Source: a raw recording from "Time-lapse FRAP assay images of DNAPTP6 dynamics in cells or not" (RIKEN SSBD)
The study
DNAPTP6 (SPATS2L) is a stress-granule protein that binds RNA G-quadruplexes (rG4). The movies from this record show cell-free condensates of purified protein: three FRAP recordings (protein alone, with the rG4 oligomer TERRA, with the non-rG4 control mTERRA) and one unbleached time-lapse in PEG. Bleach spot size and pulse number differ between FRAP recordings.

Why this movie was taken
It is the mTERRA control (30 uM protein, 300 ng mTERRA, 40 mM NaCl, according to the acquisition name). No cells are present. Grey is fluorescein-labelled DNAPTP6; the RNA is not shown. Single confocal plane, one panel, field 11.9 um wide, 0.0202 um per pixel. 60 frames cover 0 to 283.3 s: frames 1-5 (0-20 s) are pre-bleach; frames 6-10 are at 22.7, 25.5, 28.3, 31.0 and 33.3 s; later frames are 5 s apart. Four 0.53 s bleach pulses, inferred to fall just before frames 6-9, target one 0.51 um spot 43% from left, 54% from top; post-bleach starts at frame 9. Frames were binned, smoothed and given fixed contrast, without drift, focus or fading correction. Temperature and time since mixing are unknown.

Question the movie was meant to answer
How does fluorescence in the bleached spot behave over time after bleaching, when the condensates contain a non-rG4 RNA?

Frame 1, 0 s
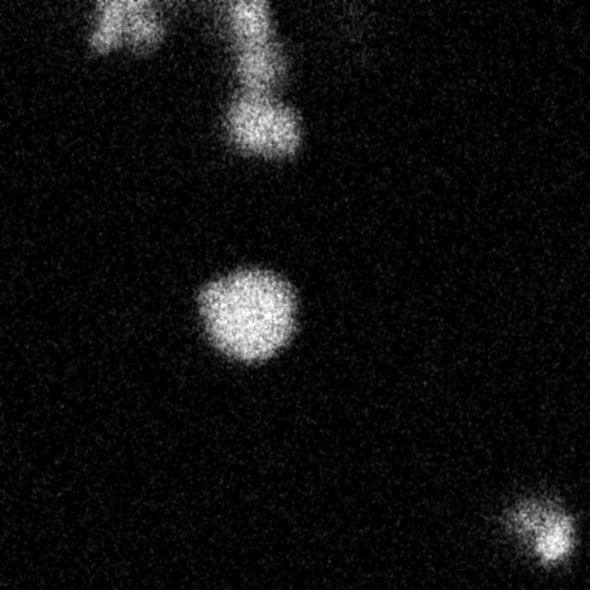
Purified DNAPTP6 has separated from solution into protein-rich condensates, with no cell or stress-granule machinery around them. Proteins of this kind typically condense through many weak, reversible contacts, often involving disordered regions and bound RNA; which contacts hold DNAPTP6 together cannot be read here. The fluorescein reports protein only, so the presence of mTERRA inside the condensates is assumed.

The protein is strongly partitioned: the condensates are bright and the surrounding solution is nearly dark, leaving little visible dilute pool. The central condensate, about 2 µm across, is evenly filled and nearly round, as surface tension would produce, but a small shoulder on one side has not been smoothed away. Nearby, several bodies are joined in a knobbly chain, and another pair looks unequal in brightness, perhaps because its parts sit at different depths. Such incomplete rounding suggests slow fusion or a viscous, partly gelled material, though one still frame cannot separate arrested from ongoing fusion.

Bleaching will target a 0.51 µm spot near the centre of the round condensate. Because unbleached protein will surround it, mobile molecules could refill it by internal diffusion; a bound or entangled network would leave it dark. This is the intact, pre-bleach reference state.

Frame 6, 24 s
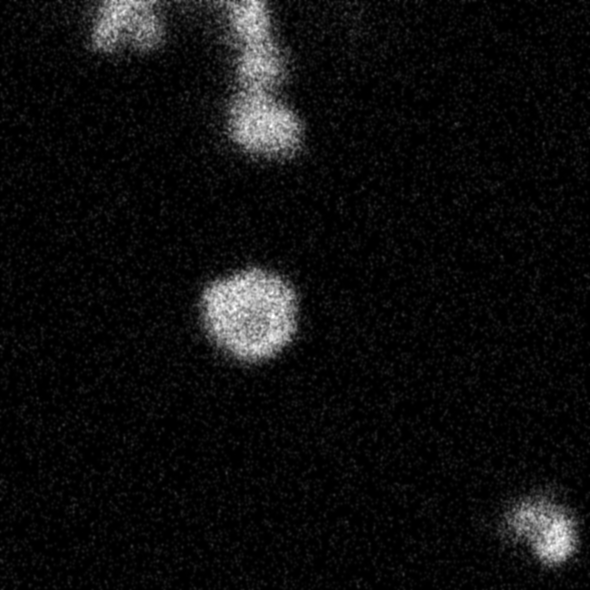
The first bleach pulse has destroyed some of the fluorescein on DNAPTP6 inside the round condensate, leaving a dim patch at the target, about 30% darker than before. The DNAPTP6 there is presumably still present but no longer visible. By the acquisition timing this is about 22.7 s, after one of four pulses, so the remaining signal mostly reflects incomplete bleaching and cannot be read as recovery.

The patch is still localised, so the protein did not mix across the whole 2 µm body between pulse and scan. It is already about 0.7 µm wide, however, and the condensate as a whole has lost about a tenth of its signal, more than the nominal 0.51 µm spot contained, while the neighbouring chain lost none. The pulse therefore probably bleached DNAPTP6 beyond the target, as a focused beam's flanks would; fast exchange through the spot during the pulse is the other possibility.

Before the pulse, the condensate stayed evenly filled, with no comparable dim spot. Its shoulder and the neighbouring knobbly chain persisted, so any rounding or fusion is too slow to see in 20 s, consistent with viscous or gelled material. The distant pair now looks more equal in brightness, probably from a small shift in depth rather than protein transfer.

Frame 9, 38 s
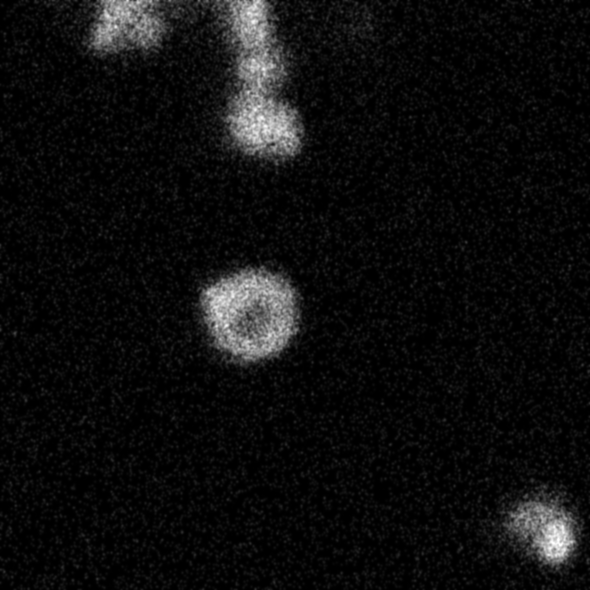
The repeated pulses have bleached more fluorescein on DNAPTP6 at the target, turning the first dim patch into a distinct, still partly fluorescent hollow holding a little over 40% of its original signal. By the acquisition timing this frame falls at about 31.0 s, just after the fourth pulse, so it is the starting point for recovery and says nothing yet about its extent. Because the losses accumulated across gaps of roughly 2.7 s, exchange with unbleached protein did not keep pace with bleaching. The remaining signal could be surviving dye, protein that moved in between pulses, or out-of-focus light from above and below.

The hollow is about 0.8 µm wide, more than the nominal 0.51 µm spot. It was nearly that wide after the first pulse, which favours spread of the bleaching light over bleached protein creeping outward between pulses. The surrounding rim has also dimmed in step with the pulses, by roughly 13%, most on the sides nearest the target and least at the far shoulder, and the whole condensate has lost nearly a quarter of its signal while the neighbouring chain has lost none. Scattered or flanking bleach light explains this most simply, though a small fast-moving fraction could also carry bleached protein to the rim. The rim still holds ample fluorescent protein as a reservoir for refilling.

The condensate keeps its outline and shoulder, so bleaching caused no visible collapse. The distant pair is clearly unequal again, favouring a depth fluctuation over protein transfer.

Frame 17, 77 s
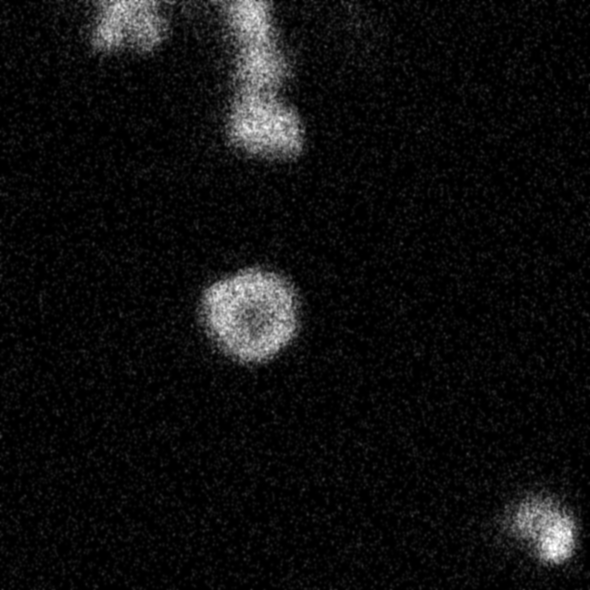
DNAPTP6 in the bleached core is exchanging only weakly with the bright protein around it. By the acquisition timing this frame falls at about 68 s, some 37 s after the last pulse, and the hollow is still plain. The core may have gained two or three percent of its original signal, but that is no larger than the variation between frames, so any recovery so far is slight.

Unbleached protein lies only a few tenths of a micrometre away, and a freely flowing liquid would be expected to refill so small a spot within seconds. Even diffusion at 0.001 µm²/s would have filled much of the hollow by now. If all the protein is mobile, its diffusion is probably no faster than one or two ten-thousandths of a µm²/s; otherwise a large fraction is held in long-lived contacts. Either would suit a very viscous or gel-like interior. The hollow has not widened either, which argues against extensive outward spread of bleached molecules.

The shoulder and the necks in the neighbouring chain also persist, so slow internal mixing goes with slow relaxation of shape. Whether mTERRA contributes cannot be judged from this movie alone.

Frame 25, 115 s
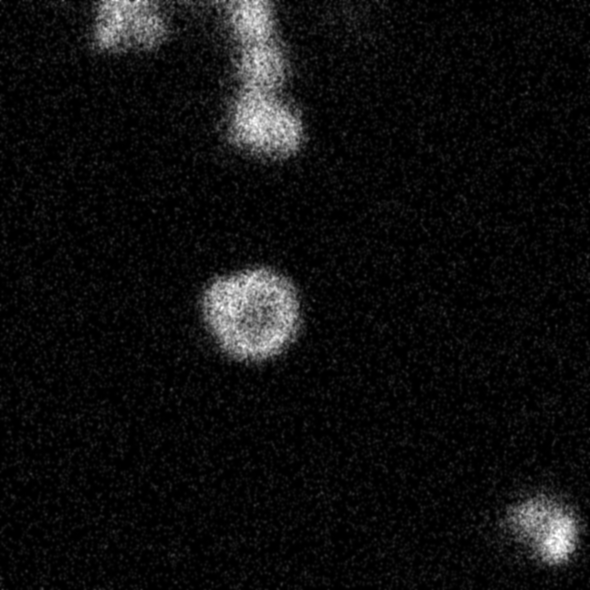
DNAPTP6 is mixing slowly inside the round condensate. By the acquisition timing this frame falls at about 108 s, some 77 s after the last pulse, and the bleached core remains visible but is shallower. Measured against the unbleached neighbours, the core has risen from about 43% of its original signal just after bleaching to about 50%. The gain between successive frames is lost in their flicker, but over the whole time since the last pulse it is clear.

The hollow has not become wider, staying near 0.8 µm, so outward creep of bleached molecules cannot be seen directly. Slow interdiffusion remains possible, because at this pace the hollow would lose depth before its spread became measurable. If most molecules are mobile, the slow gain puts diffusion at roughly one ten-thousandth of a µm²/s; alternatively, a mobile minority moves through a largely bound network. The neighbouring chain and pair have brightened by about 4% rather than fading, so part of the raw gain reflects a field-wide rise in signal and not exchange.

The shoulder and chain necks have not rounded off, so limited molecular exchange still coexists with a body that barely flows.

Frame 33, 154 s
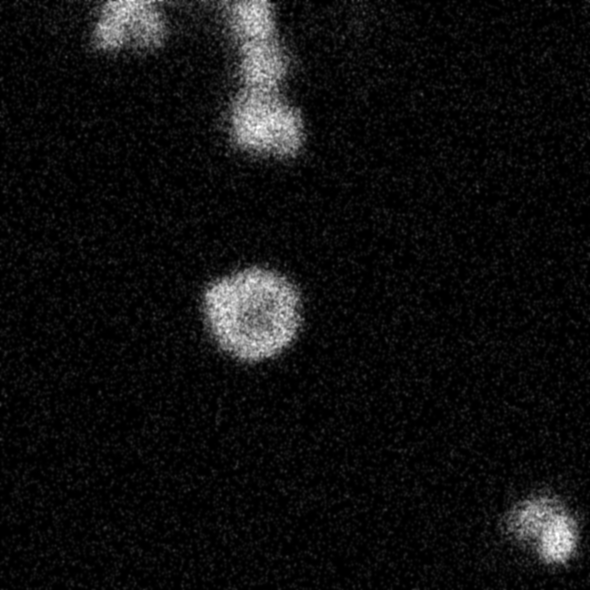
DNAPTP6 inside the round condensate shows no clear further recovery. By the acquisition timing this frame falls at about 148 s, some 117 s after the last pulse, and the bleached core still holds only about half its original signal. Its depth and edge vary between frames by as much as they differ from start to end, so the slow gain seen earlier has not continued measurably.

A pause like this could mean that a small mobile fraction has already exchanged, leaving most protein in long-lived contacts. It could equally be very slow diffusion, whose gain over 40 s would be too small to see as the gradient weakens. Imaging fading is not hiding a gain, because the unbleached neighbours have become about 6% brighter than at the start. The persistent contrast with the bright rim shows that the condensate has not mixed through.

The condensate's shoulder and the chain's lobed end also hold their shapes, again fitting a gel-like or highly viscous material.

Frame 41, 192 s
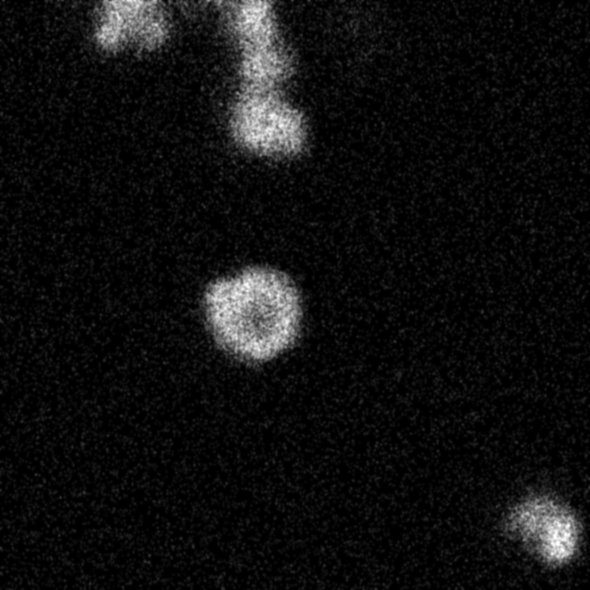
DNAPTP6 in the round condensate still has not mixed through. By the acquisition timing this frame falls at about 188 s, some 157 s after the last pulse, and the bleached core remains dimmer than the protein around it. It keeps about 51% of its original signal throughout the interval, with depth and edge wavering from frame to frame, so no further recovery can be claimed.

The longer wait sharpens the constraint. If most molecules diffused freely even at two ten-thousandths of a µm²/s, the core should by now have regained clearly more signal than it has. Its persistence leans toward slower movement still, below about one ten-thousandth, or a large fraction in long-lived contacts. The unbleached neighbours have brightened by about 8%, so fading is not masking a gain; the small rise in the core's raw signal is matched by theirs.

The condensate's shoulder also survives, and the chain's end lobe stays necked and uneven, so neither body has visibly relaxed toward a sphere.

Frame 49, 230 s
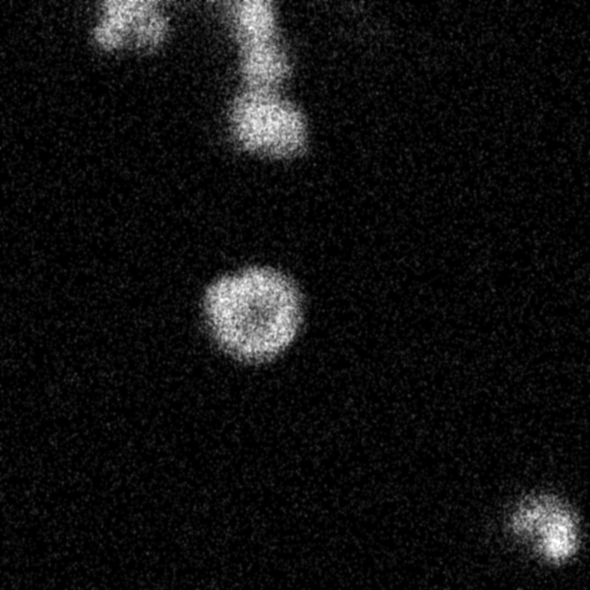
DNAPTP6 in the round condensate shows no measurable further mixing. By the acquisition timing this frame falls at about 228 s, some 197 s after the last pulse, and the bleached core is still a dim patch inside a bright rim. Its depth and edge waver between frames without a steady trend.

If most of the protein were mobile, a core this small surviving so long would put diffusion near or below one ten-thousandth of a µm²/s. A largely bound population with a small mobile fraction fits equally well. Supply is not limiting, because the surrounding rim remains bright and holds far more protein than the core.

The condensate's shoulder and the chain's neck also persist. Slow flow would explain this, but the bodies barely move and may be stuck to the glass, which could also hold them out of round. Shape is therefore weaker evidence for a gel than the persistent bleached core.

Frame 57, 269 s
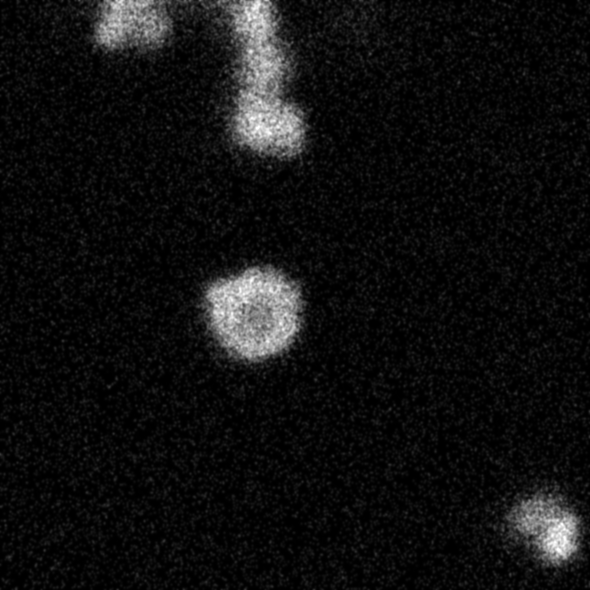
DNAPTP6 in the round condensate is still exchanging, but only just. By the acquisition timing this frame falls at about 268 s, some 237 s after the last pulse, and the core remains dimmer than the intact rim. No trend stands out between neighbouring frames, yet averaged over the interval the core holds about 55% of its original signal relative to the unbleached neighbours, against 51% around 150-190 s. Recovery is therefore incomplete and very slow, and it has not reached a clear plateau.

The core also keeps its place relative to the shoulder, and the shoulder keeps its orientation. This argues against rotation or internal streaming and leaves molecular exchange as the main route for refilling, which is evidently slow. Long-lived protein contacts, perhaps reinforced by RNA, are a probable cause. A further possibility is that the repeated pulses cross-linked protein locally, making the core less mobile than the rest.

With mTERRA in the mix, the condensate therefore behaves as a slowly exchanging, gel-like or very viscous body. Whether that reflects the RNA or DNAPTP6 itself needs the protein-alone and TERRA recordings, allowing for their different bleach settings.

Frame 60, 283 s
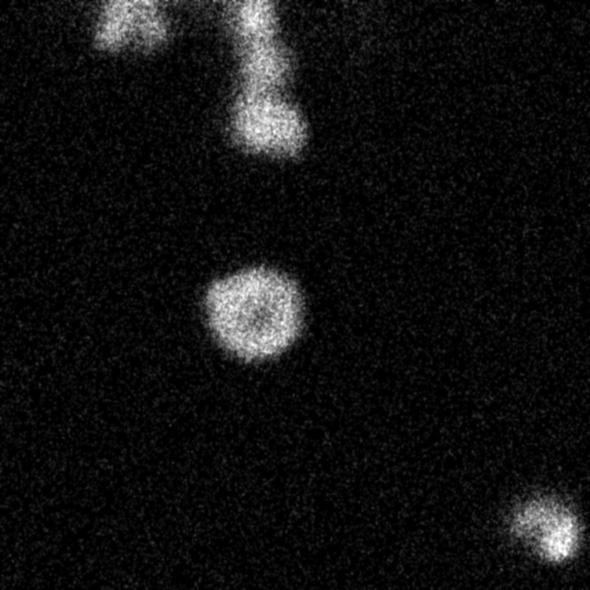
DNAPTP6 in the round condensate still has not mixed through when the recording ends, about 252 s after the last pulse. The bleached core remains dimmer than the rim, with small changes no larger than the frame-to-frame flicker. The shoulder keeps its reach and position, so the condensate has not rounded.

Over the whole movie, the spot lost signal stepwise during the pulses, then crept back from about 43% to 55% of its original signal when measured against the unbleached neighbours, regaining roughly a fifth of what was bleached. The gain was a little faster at first but did not stop. Most bleached DNAPTP6 in the core has therefore not been replaced over four minutes, either because it sits in long-lived contacts or because the interior is extremely viscous. One slow population at about 0.00005 µm²/s and a roughly one-third mobile fraction moving several times faster fit about equally, so the mobile fraction stays uncertain.

The unbleached neighbours brightened by about 10%, so fading hid nothing and the raw signal overstates recovery. The bleached condensate's total signal also rose slightly more than theirs; protein entering from solution or from above and below the plane could do this, as could a change of focus. Bleaching an internal spot tests mixing within the condensate, so exchange with the surrounding solution stays unresolved. The result comes from one condensate, and mTERRA's contribution remains open.

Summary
Purified DNAPTP6, mixed with mTERRA (not imaged), formed condensates without any cellular machinery. Weak multivalent contacts typically drive such condensation, though the contacts involved here are not visible. Little labelled protein remained in the surrounding solution. Before bleaching (0-20 s), the central condensate, about 2 µm across, was evenly filled and nearly round apart from a small shoulder, while its neighbours were joined in a necked chain.

Four pulses between about 20 and 31 s destroyed fluorescein stepwise, leaving a distinct dim core, about 0.8 µm wide, at 31 s by the acquisition timing (labelled 38 s). The rim lost about 13% and the whole condensate nearly a quarter of its signal, while the unbleached neighbours lost none. Ample fluorescent protein remained close by, yet the core crept back only from about 43% to 55% of its original signal by 283 s, without widening. DNAPTP6 therefore mixed slowly and incompletely, as in a very viscous or gel-like material, and bodies that remained out of round agree with this. The whole field drifted together by roughly 0.1 µm.

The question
Largely answered for this condensate. With mTERRA present, the spot loses fluorescence stepwise (24 and 38 s labels), then regains about a fifth of what was bleached over the following 252 s, measured against the unbleached neighbours. The gain is too small to see between successive frames but steady over minutes, reaching about 50% of the original signal by 108 s and 55% at the end, with no clear plateau. The neighbours brightened by about 10%, so fading did not hide recovery and the raw gain (to about 60%) overstates it. The mobile fraction stays open, because uniformly slow diffusion of about 0.00005 µm²/s and a roughly one-third mobile fraction moving several times faster fit about equally.

In the protein-alone recording, the core rose from about 50% to 75% of its rim within roughly two minutes, against about 50% to 60% here; the two TERRA spots rose from about 45-48% to 70% by the end, against 64% here. Slower mixing with mTERRA than without RNA is thus suggested, but not shown. Each recording follows one condensate, bleach settings differ, time since mixing is unknown, and neighbours dim in both other movies, with the protein-alone body going out of focus late.

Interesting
1. The unbleached rim dimmed in step with the pulses, most on the sides nearest the target, and the first pulse alone removed more signal than the target spot contained. Bleach light reaching beyond the spot is the simplest explanation; a fast mobile fraction spreading bleached protein during the pulses could add to it. High confidence in the loss, moderate in the cause. Repeat with one brief, weaker pulse and fast imaging, and measure the bleach profile in a fixed sample.

2. The condensate's shoulder and the chain's necks last throughout, so fusion may be arrested by gelation. The shared drift suggests all the bodies are held by the glass, which could also block rounding. Persistence: high confidence; cause: low. Bring condensates together with optical tweezers on passivated glass, at several ages after mixing.

3. The bleached core stays in place relative to the shoulder, suggesting a network without internal flow. Repeated pulses might also have cross-linked protein there. Moderate confidence in the lack of flow, low in cross-linking. Vary the bleach dose, bleach half-condensates, and track embedded beads.

